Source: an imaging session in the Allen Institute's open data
# Motor cortex cells that register when a brain-driven water port starts to move

In the upper layers of one mouse's motor cortex, a single neuron was given control of a water port. When that neuron brightened, the port stepped towards the mouth. The result came straight back into the same patch of cortex. Four other cells responded within about 55 milliseconds when the port moved after a pause, even by a single half-millimetre step. The cell that drove the port and the cells that most clearly registered its movement were different cells.

The session also contains what looks like a learning curve, with success rising from 67% to 97% of trials. Roughly half of that rise needs no change in the neuron's bursts. Its background glow crept up by 9% and pushed the port along between them.

## The circuit and the task

Layer 2/3 of motor cortex combines input from sensory cortex, thalamus and its own recurrent connections, and passes the result to deeper output layers. A brain–computer interface makes one of its cells, the conditioned neuron, directly responsible for reward. In published work with this task, mice raise that neuron's activity within tens of trials while most surrounding cells change little (Daie and colleagues, bioRxiv, 2026).

Here 31 hand-picked cells were imaged in primary motor cortex of a seven-month-old female, in a field of view noted as new. They lay about 100 micrometres deep, near the top of layer 2/3. The mouse carried a calcium indicator targeted to cells with a history of expressing the glutamate transporter VGLUT2. It had also received a virus that expresses the indicator jGCaMP8s in neurons generally, so the cells cannot all be assumed to be excitatory.

Nearly four minutes of rest preceded 90 trials lasting 16 minutes in all. Each trial began with the port withdrawing, followed 176 milliseconds later by a tone. The conditioned neuron then had ten seconds to bring the port within reach, which took about 13 steps, and a lick released the water. Stepping sped up as the cell's fluorescence rose above a threshold near its median resting brightness, and lagged it by about 0.37 seconds. The mouse earned water on 75 trials. It sat in a tube, so there was no running to measure.

Activity is given below as a percentage of each cell's baseline fluorescence, which includes some light from surrounding tissue. In the figures, shading shows standard errors.

## Four cells register the start of the port's movement

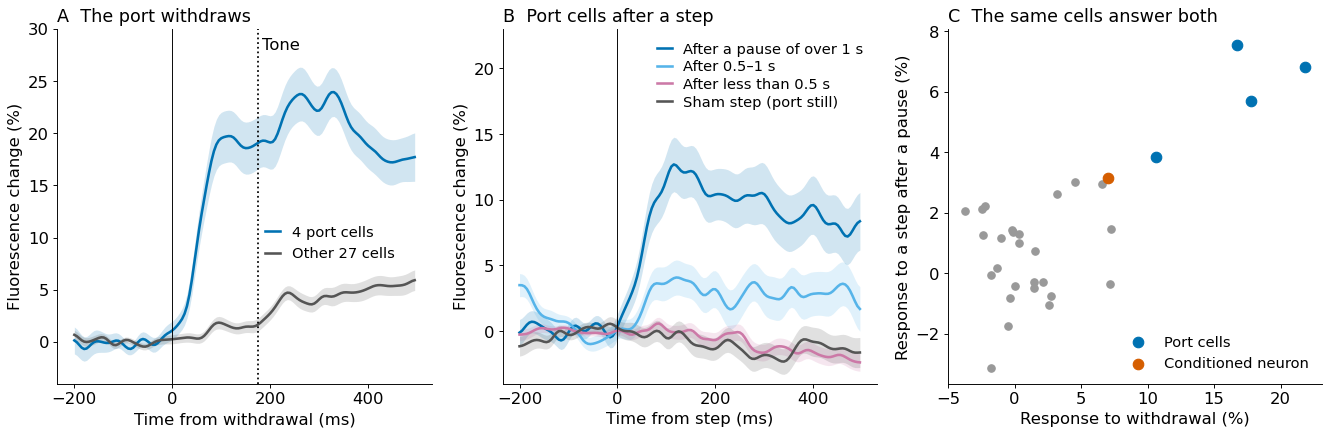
When the port withdrew, four of the 31 cells brightened by 11–22% before the tone had sounded. The other 27 averaged 1% in that interval, and rose by a few percent more only after the tone. The four "port cells" reached half of their early response 55 milliseconds after the withdrawal command. That figure is uncertain by about one imaging frame, or 17 milliseconds.

The same four were also the strongest responders to a separate event, a forward step of the port after at least half a second of stillness. Averaged over more than 200 such steps they rose by 4–8%, again reaching half height at 55 milliseconds. One step, a thirteenth of the full journey, thus evoked about 40% of the response to withdrawal. The step response did not depend detectably on the port's position, and it was similar earlier and later in the session, at 6.9% and 6.3%.

The preceding pause mattered a great deal. The cells rose by 10% after more than a second of stillness, but by only 3% after half a second to a second. Steps that came sooner, nearly four-fifths of all steps, produced no further rise and at most propped up the fading response to earlier ones. These cells seem to signal that the port has started to move, as they would if their input adapted quickly and took a second or more to recover.

Because the conditioned neuron causes each step, the port cells might simply have been following that neuron. They were not. At moments when its activity would have produced a step but the port was still, between trials or at rest, they changed by less than 1%. A mechanical jolt of the image is also unlikely, since the response was confined to a few cells and outlasted the step by hundreds of milliseconds.

The speed points to sensory input. In the published apparatus, a pole on the port provides feedback through the whiskers. Stimulating whisker sensory cortex is known to excite some layer 2/3 cells of whisker motor cortex at short latency (Sreenivasan and colleagues, Neuron, 2016). That route is a plausible guess here, although motor noise or a quick facial twitch could also drive the cells.

The conditioned neuron itself rose by 3% after a step, which was not reliable, and by a borderline 7% after withdrawal. The feedback reached its neighbourhood, with no firm evidence that it reached the controlling cell.

## Background brightening explains roughly half of the recovery

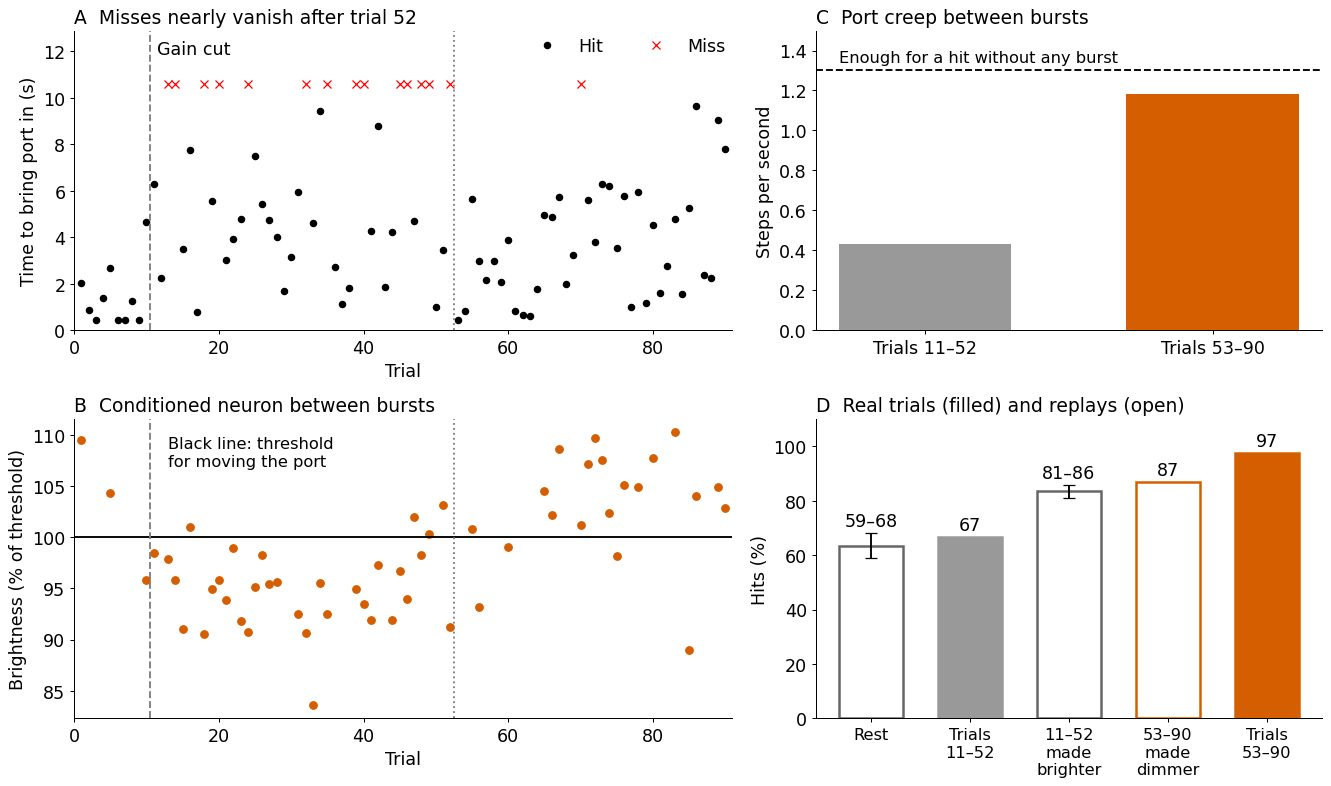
The first ten trials were very easy. All succeeded, in a median of 1.1 seconds. The gain between fluorescence and port speed was then cut 4.4-fold, and only 28 of the next 42 trials succeeded. From trial 53 onward, with no further change of settings, 37 of 38 succeeded. That dividing point was chosen after seeing the results.

Between bursts, the conditioned neuron was not equally bright in these two periods. In trials 11–52 it sat about 6% below the threshold for moving the port. In trials 53–90 it sat about 3% above. Flicker around the threshold always produced some steps, but this creep nearly tripled, from 0.43 to 1.18 steps per second. A steady 1.3 steps per second would win a trial with no burst at all.

Rewards accordingly became cheaper. All 28 successes in the earlier period involved a burst of about 75% or more, whereas 10 of the 37 later successes did not. The neuron's activity in the second that drove the final approach fell from 77% to 56%.

A replay of the recorded fluorescence through the port's control rule, tuned on the 80 harder trials, matches nearly all of their outcomes. Adding only the extra background to the earlier period raises its successes from 28 to between 34 and 36 of 42, depending on details of the replay. That closes roughly half to three-fifths of the gap. The reverse test, dimming the later period, removes about a third of the gap, although it is flattered by activity that followed real rewards. The successes it removes all came after trial 70, so the recovery began with bursts and was then kept up with help from the background. Even the neuron's activity at rest would have won about 60–70% of trials at the harder setting, much as the mouse did at first.

A probable cause of the brightening is a slow shift of the tissue relative to the microscope. The live image slid sideways and came to match its reference less well, while the backgrounds of other cells changed by anything from a 17% fall to a 13% rise. The typical cell brightened by only 3%, however. A rise in steady firing or lingering calcium cannot be excluded, since the conditioned neuron's background was also high during the very active first ten trials. In either case, success rate here overstates any improvement in the neuron's bursting.

## The conditioned neuron's bursting shows no lasting change

Some real change may remain. The conditioned neuron's bursts, counted as peaks above 50%, rose from 11.8 to 15.4 per minute between the two harder periods, with little change in size. Its mean activity, with the slow background removed, rose from 31% to 40%. This was the largest increase among the 31 cells. The published sparse learning would predict that, but so would dividing the session by the successes that this very cell produced.

The increase was within the range of the cell's own slow fluctuations (p about 0.1), and it did not last. In the final 20 trials activity was back at 33%, yet every trial succeeded. The cell already burst 13.6 times per minute at rest, and it was most active in the first ten trials, at 63%. It had no reliable response in the first second after the tone and did not detectably acquire one, although the published protocol deliberately picks cells that respond weakly at trial start.

Its average signal peaked about 0.2 seconds after reward, and 74% of its activity fell in the 55% of the session when it could not move the port. The rules of the task are enough to produce such an excess. Bursts came in clusters, an early burst ended the trial, and the next trial could not start until the cell fell quiet. Rest activity replayed through the same rules put 57% of its signal into 36% of the time. Between 1.5 and 4 seconds after real rewards the cell was back at its average level, with no sign that reward sustained its input.

The clusters were nonetheless costly. The wait after reward ranged from 3.2 to 22 seconds, and time beyond the minimum consumed nearly a quarter of the session. One reading is that the cell followed slow swings in its input, perhaps of arousal, that were present before the task began.

## Successful bursts belong to a wider event

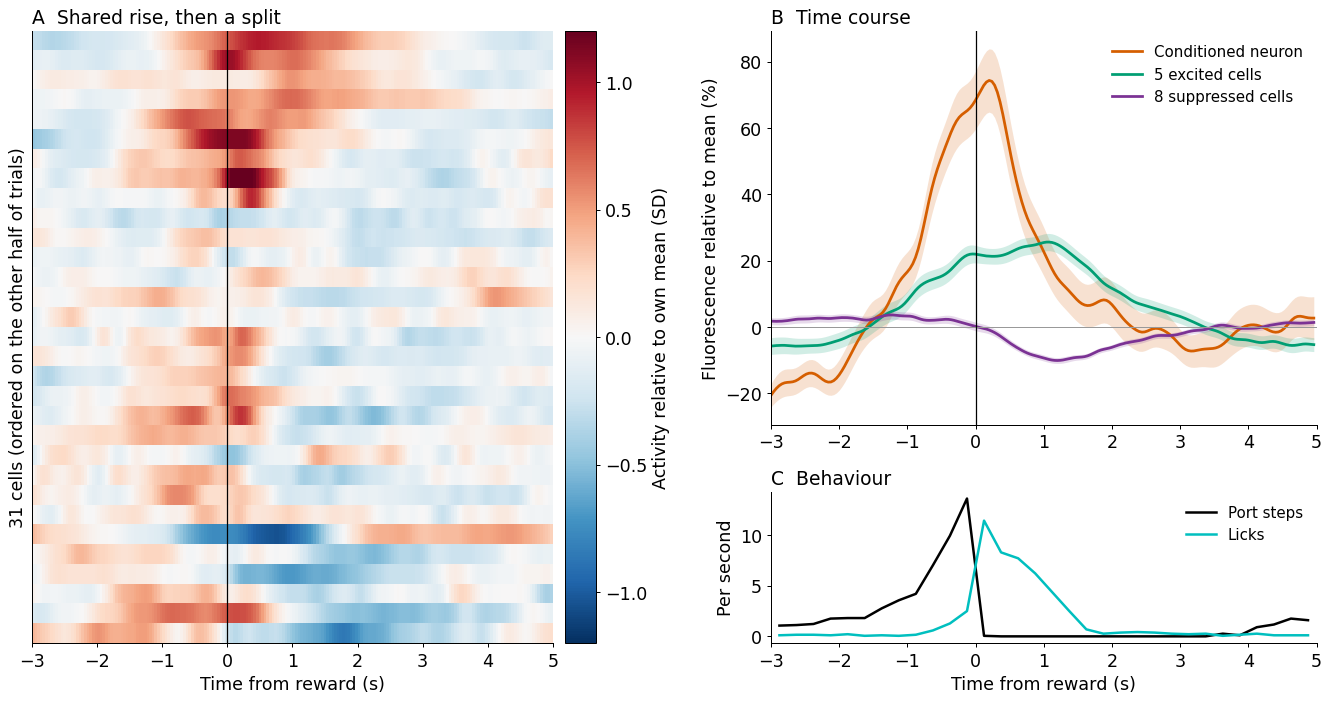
In the last second before the port arrived, 16 of the other 30 cells rose above their usual level by more than time-shifted comparisons allow, and one fell. The conditioned neuron rose most, 42% above its session mean, as expected when its own activity defines success. The others rose by 3–31%. The smallest of these changes could be light from surrounding fibres.

This event went with the approach more than with the burst. Around bursts within a second of the port's arrival, the 16 cells stood 16% above their means. Around 64 nearly as large bursts between trials, with the port still, they stayed within about 3% of their usual level. During the last second of an approach the port took about eight steps, and on 46 of the 75 successes the tongue was already touching it. Sensation and reaching for the water probably supply much of the shared rise.

A looser link did predate the task. A weighted combination of the other cells, fixed from rest alone, tracked the conditioned neuron during the task with a correlation of 0.48, against about 0.1 at best by chance. It still reached 0.39 away from rewards, mostly through swings lasting seconds, so drinking alone does not create the link.

Body movement is a probable common cause. The conditioned neuron's activity accompanied small vertical displacements of the brain, on the order of a micrometre, with correlations of 0.27 in the task and 0.43 at rest. The rest period ended with several such episodes. Without that restless stretch, the prediction from neighbours fell from 0.48 to about 0.2.

The bursts are unlikely to be mere optical effects of displacement. They typically more than doubled the cell's brightness, and motion, measured once a second, accounted for only 13% of its variance. Large bursts were just as frequent in the calm part of rest, where they came without the wider event. A reasonable guess is that the cell can burst largely alone, but is also recruited with its neighbours when the mouse fidgets or prepares to lick. Body movements were not analysed directly, so this remains an inference.

## During drinking some cells stay high and others dip

The lick that released the water came a median of 0.10 seconds after the port arrived, and licking continued about eight times per second for roughly 1.2 seconds. The shared rise now split. Between 0.75 and 2.25 seconds after reward, five cells stood 14–24% above their session means and eight stood 3–13% below. Four of the five had already risen during the approach. The average over all 31 cells was back at its usual level, at +0.3%, so an ordinary total concealed a different set of active cells.

There was a coarse order. One cell peaked about 0.3 seconds before reward, the conditioned neuron just after it, and two others at about 0.6 and 1.1 seconds. The last of these had not risen during the approach at all. Suppressed cells reached their troughs between 0.4 and 2.3 seconds. Finer ordering repeated only loosely between halves of the trials (rank correlation typically about 0.5 across 14 cells), so there is no evidence of a precise sequence.

Three of the four port cells were among the suppressed. Loss of input from the moving port is probably not the whole reason, because they stayed near or above their means after time-outs, when the port also stopped. Active inhibition is plausible: in whisker motor cortex, about half of layer 2/3 cells reduce their firing when whisking begins (Sreenivasan and colleagues, 2016).

Licking moves the brain, and some of these changes may be optical. Three of the eight cells dimmed much more on rewards with larger displacement, and the five excited cells rose about three times as much. Allowing for motion shrinks both effects considerably, leaving it unclear which group is the larger. Still, at least six of the eight remained reliably suppressed on the half of rewards with the least displacement.

Licking itself waned. Licks in the three seconds after reward fell from 14 over the first ten rewards to 7 over the last ten. The last successes therefore came while the mouse was working less at the port, perhaps as its thirst faded.

## One cell swings on and off, and pauses around reward

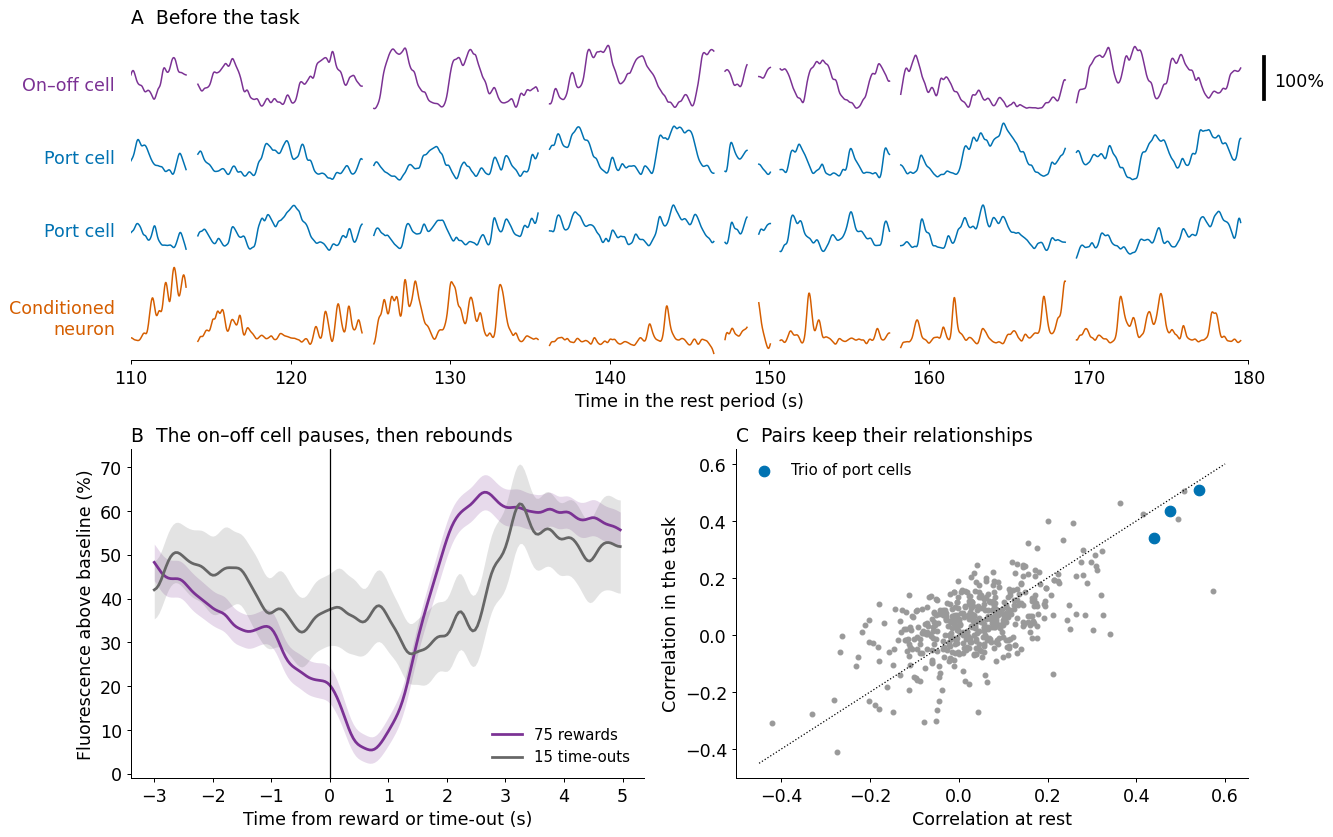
The conditioned neuron fired brief bursts from a low baseline. One other cell behaved quite differently. It spent about half its time in the upper part of its range, both at rest and in the task. At rest it doubled its brightness and fell back again, with a median of 3.8 seconds between peaks. The intervals were irregular, the middle half spanning 3.3 to 5.8 seconds, so this was no steady oscillator.

It reliably paused around reward. From a session mean of 44%, it fell to 5% about 0.7 seconds after reward, with more than half of that fall coming during the port's approach, before any water. It then rebounded to 64% at about 2.7 seconds. It was below its mean just after 67 of the 75 rewards. Its level at that time averaged 8%, compared with 36% after trials that timed out. The pause was nearly as deep on nine rewards that came without a large burst of the conditioned neuron, so those bursts do not seem needed to silence it.

This cell was the only one to fall reliably before the port arrived. Its sustained activity and deep pauses would suit a cell that is active in stillness and inhibited during action, possibly an interneuron labelled by the virus. That identity is a guess. It was also the cell that dimmed by 17% over the session, so it may be sensitive to tissue position, but its pause persisted on the rewards with least brain motion. Slow changes in blood vessels can also modulate fluorescence, although a twofold swing that the rest of the population did not share is hard to explain that way.

## The groupings were there before the first trial

Pairs of cells largely kept their relationships from rest to task. The typical pair was nearly independent, with a correlation of about 0.04. But across all 465 pairs, the pattern of correlations at rest matched that in the task with a correlation of 0.63. The match was 0.60 after allowing for measured brain motion, and 0.44 using only the calm part of rest.

The port cells give the clearest case. Three of the four already fluctuated together at rest, with no port movement to drive them. Their correlations of 0.44–0.54 made up three of the six strongest pairs in the sample. Their frame-to-frame noise was independent, so they were not duplicate measurements of the same spot. The fourth port cell was nearly independent of the trio, which shows that responding to the same event does not guarantee membership of the same group.

At rest the trio tended to alternate with the on–off cell, with correlations of −0.21 to −0.42, and was almost unrelated to the conditioned neuron. Shared input, perhaps from spontaneous whisker movement, could bind the trio together. Mutual connections could do the same, and correlations cannot tell these apart.

In this one mouse, the task seems mostly to have engaged groupings that already existed. Many cells joined the conditioned neuron as the port came in, a few reported the start of its movement within tens of milliseconds, and drinking rearranged both sets. Prompt local feedback is an ingredient that a circuit could use to discover which of its cells controls the port. These sixteen minutes show that the feedback was present, but leave open whether the circuit had begun to learn from it.

